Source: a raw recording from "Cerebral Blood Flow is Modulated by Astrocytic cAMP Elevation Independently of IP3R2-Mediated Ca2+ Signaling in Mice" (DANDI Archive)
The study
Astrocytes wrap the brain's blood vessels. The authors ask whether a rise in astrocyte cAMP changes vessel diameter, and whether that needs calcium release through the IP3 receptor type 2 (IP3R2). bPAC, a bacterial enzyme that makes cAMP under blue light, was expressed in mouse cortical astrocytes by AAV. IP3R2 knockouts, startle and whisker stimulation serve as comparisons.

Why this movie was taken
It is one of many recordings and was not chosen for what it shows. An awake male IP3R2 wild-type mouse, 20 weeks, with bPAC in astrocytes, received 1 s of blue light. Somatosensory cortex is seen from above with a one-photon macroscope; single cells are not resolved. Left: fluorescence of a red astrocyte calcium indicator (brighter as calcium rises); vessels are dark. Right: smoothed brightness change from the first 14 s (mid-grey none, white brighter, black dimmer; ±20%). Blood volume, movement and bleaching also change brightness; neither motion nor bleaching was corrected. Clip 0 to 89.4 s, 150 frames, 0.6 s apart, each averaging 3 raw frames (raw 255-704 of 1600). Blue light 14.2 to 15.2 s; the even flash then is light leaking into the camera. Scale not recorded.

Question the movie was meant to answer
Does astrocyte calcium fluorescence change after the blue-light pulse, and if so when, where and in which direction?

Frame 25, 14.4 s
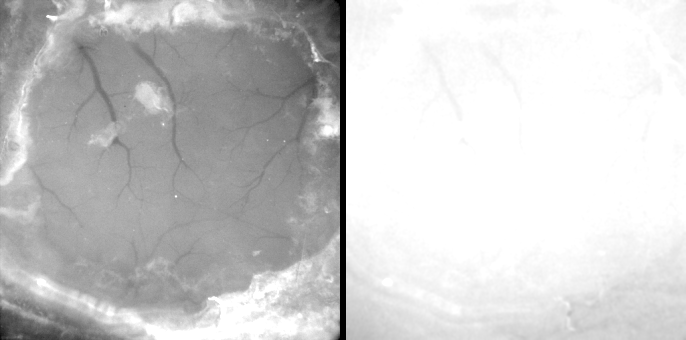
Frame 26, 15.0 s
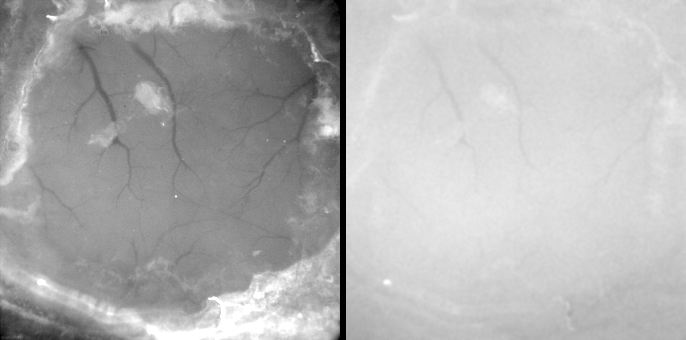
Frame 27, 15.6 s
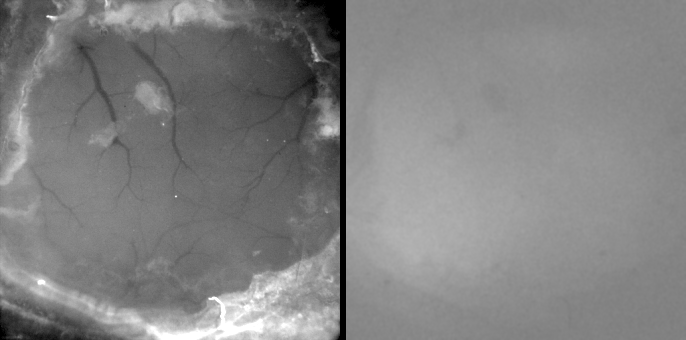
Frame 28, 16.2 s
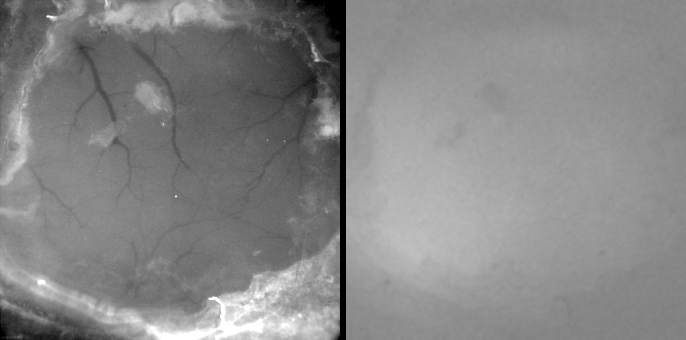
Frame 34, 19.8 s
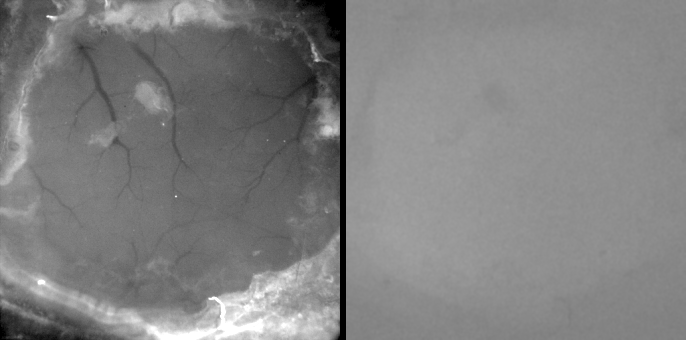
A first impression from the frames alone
Astrocyte indicator signal keeps growing in the dark after the pulse, consistent with a brief calcium rise. Frames and notes: after the leaked light is gone, the excess grows from about 5-6% (15.6 s) to 7-8% (16.2 s) in the strongest region and is still about 6% at 19.2 s. The bordering tissue does not follow, and the pale patches beside the large vessels lag. Knowledge: a direct blue-light brightening of a red indicator should decay in the dark, not grow. From the notes, not these frames: a second trial in this mouse repeated the rise, and a knockout recording did not grow at this moment. Inference: store release through IP3R2, triggered directly or indirectly by cAMP. Arousal from seeing the flash, recovery of light-dimmed calcium-bound indicator, or reduced blood absorption could also contribute.

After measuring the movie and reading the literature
Astrocyte signal rises briefly after blue light ends
After a one-second blue flash, the red astrocyte calcium signal rose for a further 0.6 to 1.2 seconds in the dark in all four recordings from three normal mice, but not across the cortex of the single mouse lacking a calcium-release channel; no control recording was available to say whether cAMP, the mouse noticing the light, or the dye's own reaction to blue light caused it.

What could not be tested comes first. There was no indicator-only mouse, no calcium-insensitive red protein, no trial with shielded eyes, no blood-volume channel and only one knockout. The cause of the rise is therefore open; only its presence and timing are measured.

In the main movie, an awake wild-type mouse's astrocyte signal grows in the dark. Over central cortex the excess goes from 4.0 to 5.2% between frames 27 and 28, and at the strongest site from 7.4 to 9.3%. The step is 5.3 SD from baseline steps and 0 of 109 later steps match it; motion and leaked light are negligible. Growth lasts one 0.6 s interval, then comes a plateau and a fall after 19.2 s. Bordering tissue rises too, and the pale patches are weaker, not later. Averaging three raw frames cannot turn decay into growth between two dark frames, though it hides the first dark raw frame.

It repeats in 4 of 4 wild-type trials from 3 mice (+1.2 to +3.3%). One of these, rec_16130079, is weak, since it was already rising before light-off and has larger spontaneous rises. In 0 of 1 knockouts does cortex as a whole grow (-0.59%, within its noise).

Two measurements count against reading this as IP3R2-dependent. The knockout's strongest site gains on far cortex by 1.01 points, the same as the main movie's 1.00, and 0 of 109 later steps are as large. And its frame 27 carries an even excess of about 50 counts that fades over two frames and is absent in wild types; if that is leak or another non-calcium tail, it could hide growth. A quartile version of the focal test is weaker, and one wild type shows the opposite sign (-1.49).

Calcium remains the likeliest source in wild types (about 60%, inferred), because calcium-free photoactivation of R-GECO1 should only decay. A broad rise suits arousal: awake mice without an opsin respond to cortical light in PMC10487464, the nearest paper opened, and startle raises astrocyte calcium. cAMP sensitisation of IP3R2 is plausible (abstract) but untested here. Recovery of blue-dimmed calcium-bound indicator has the right timing, and the record does not name the indicator.

The source paper could not be read; its title and record suggest that calcium was compared between these genotypes. At most, the timing in awake cortex after a bPAC pulse is new to the literature opened. The claim covers these four wild-type trials and no wider group.

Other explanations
1. Arousal calcium from seeing the flash (35%). FOR: broad, wild-type only; awake mice without the opsin dilate vessels to cortical light, attributed to seeing it (PMC10487464); startle raises astrocyte calcium (PMC6981284). AGAINST: stronger at the focus; startle session within -0.54 to +0.58%, weak because times and state are unknown.
2. cAMP-driven calcium (20%). FOR: cAMP/PKA sensitises IP3R2 (PMC5471599, abstract); focal. AGAINST: relative focal growth in the knockout too; later spontaneous wild-type bumps share the map (correlation up to 0.94 in rec_16130082, 0.80 in main); beta-receptor stimulation gave cAMP without calcium in olfactory bulb.
3. Recovery of blue-dimmed, calcium-bound indicator (20%). FOR: R-GECO1 with calcium drops about 40% after 1 s of 488 nm, half-life 0.94 s; would give focal growth in both genotypes. AGAINST: indicator not named in the record; RCaMP lacks the effect; the knockout's cortex-wide mean did not grow.
4. Haemodynamics (15%). FOR: 560 nm light is absorbed by blood; main and knockout fall together at frames 34-35; could make the knockout's even change. AGAINST: more blood should darken; no reflectance channel.
5. Other, including motion, leak, clipping, bleaching (5%). Main movie: shift at most 0.02 px, leak gone, no clipping. Leak-like tail in the knockout is not excluded.
6. Unresolved or mixed calcium (5%).

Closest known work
Nearest opened: PMC10487464 (passages). Same: blue light on mouse somatosensory cortex raising astrocyte calcium via an opsin, and awake macroscope imaging where mice without the opsin also responded, attributed to seeing the light. Differs: Gq not cAMP; calcium read under anaesthesia, awake readout was vessels. Left as new at most: the timing of a red calcium signal after a bPAC pulse in awake cortex, probably in the unread source paper.
PMC3586699 (opened, passages): blue light brightens calcium-free and dims calcium-bound R-GECO1, reversing in about a second; RCaMP unaffected. Differs: purified protein, worms.
PMC6981284 (opened, passages): air-puff startle raises astrocyte calcium without detectable cAMP. Differs: no light-made cAMP.
PMC12554215 (opened, passages): red-light cyclase in cortical astrocytes; potentiation persists in IP3R2 knockouts; blood-flow rise. No calcium trace in the passages read.
PMC13355343 (opened, passages): olfactory-bulb astrocytes; beta receptors raise cAMP only.
PMC5471599 (not opened, abstract): cAMP potentiates IP3R2.

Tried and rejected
- Leaked light (main): 12 of 678 counts remain at frame 27. Rejected for main; not for the knockout's even 50-count excess.
- Motion: at most 0.02 px in main; 0.08, 0.14, 0.28 and 0.08 px in rec_16130070, 082, 079, 114.
- Display: both panels agree.
- Averaging/excerpting: each frame averages 3 raw frames (0.6 s). Frame 26 mixes flash and dark; frame 27 is wholly dark in the main movie. Averaging a decaying signal cannot make growth between two dark frames, but it hides the first dark raw frame and the peak time. The clip starts at raw frame 255, so earlier stimuli are unseen.
- Focus as proof of bPAC: rejected; the knockout has a lower-left focus too.
- Knockout as clean negative: rejected. Matched focus-far boxes grow +1.01 and +1.30, beyond all later steps; the quartile version (+0.63 in two frames, later maximum 0.76) is within later fluctuation. The measures disagree in strength.
- Focal growth as a wild-type rule: fails in rec_16130079 (-1.49), and in main it is gone after two frames (-0.06).
- Startle session as arousal test: inconclusive.

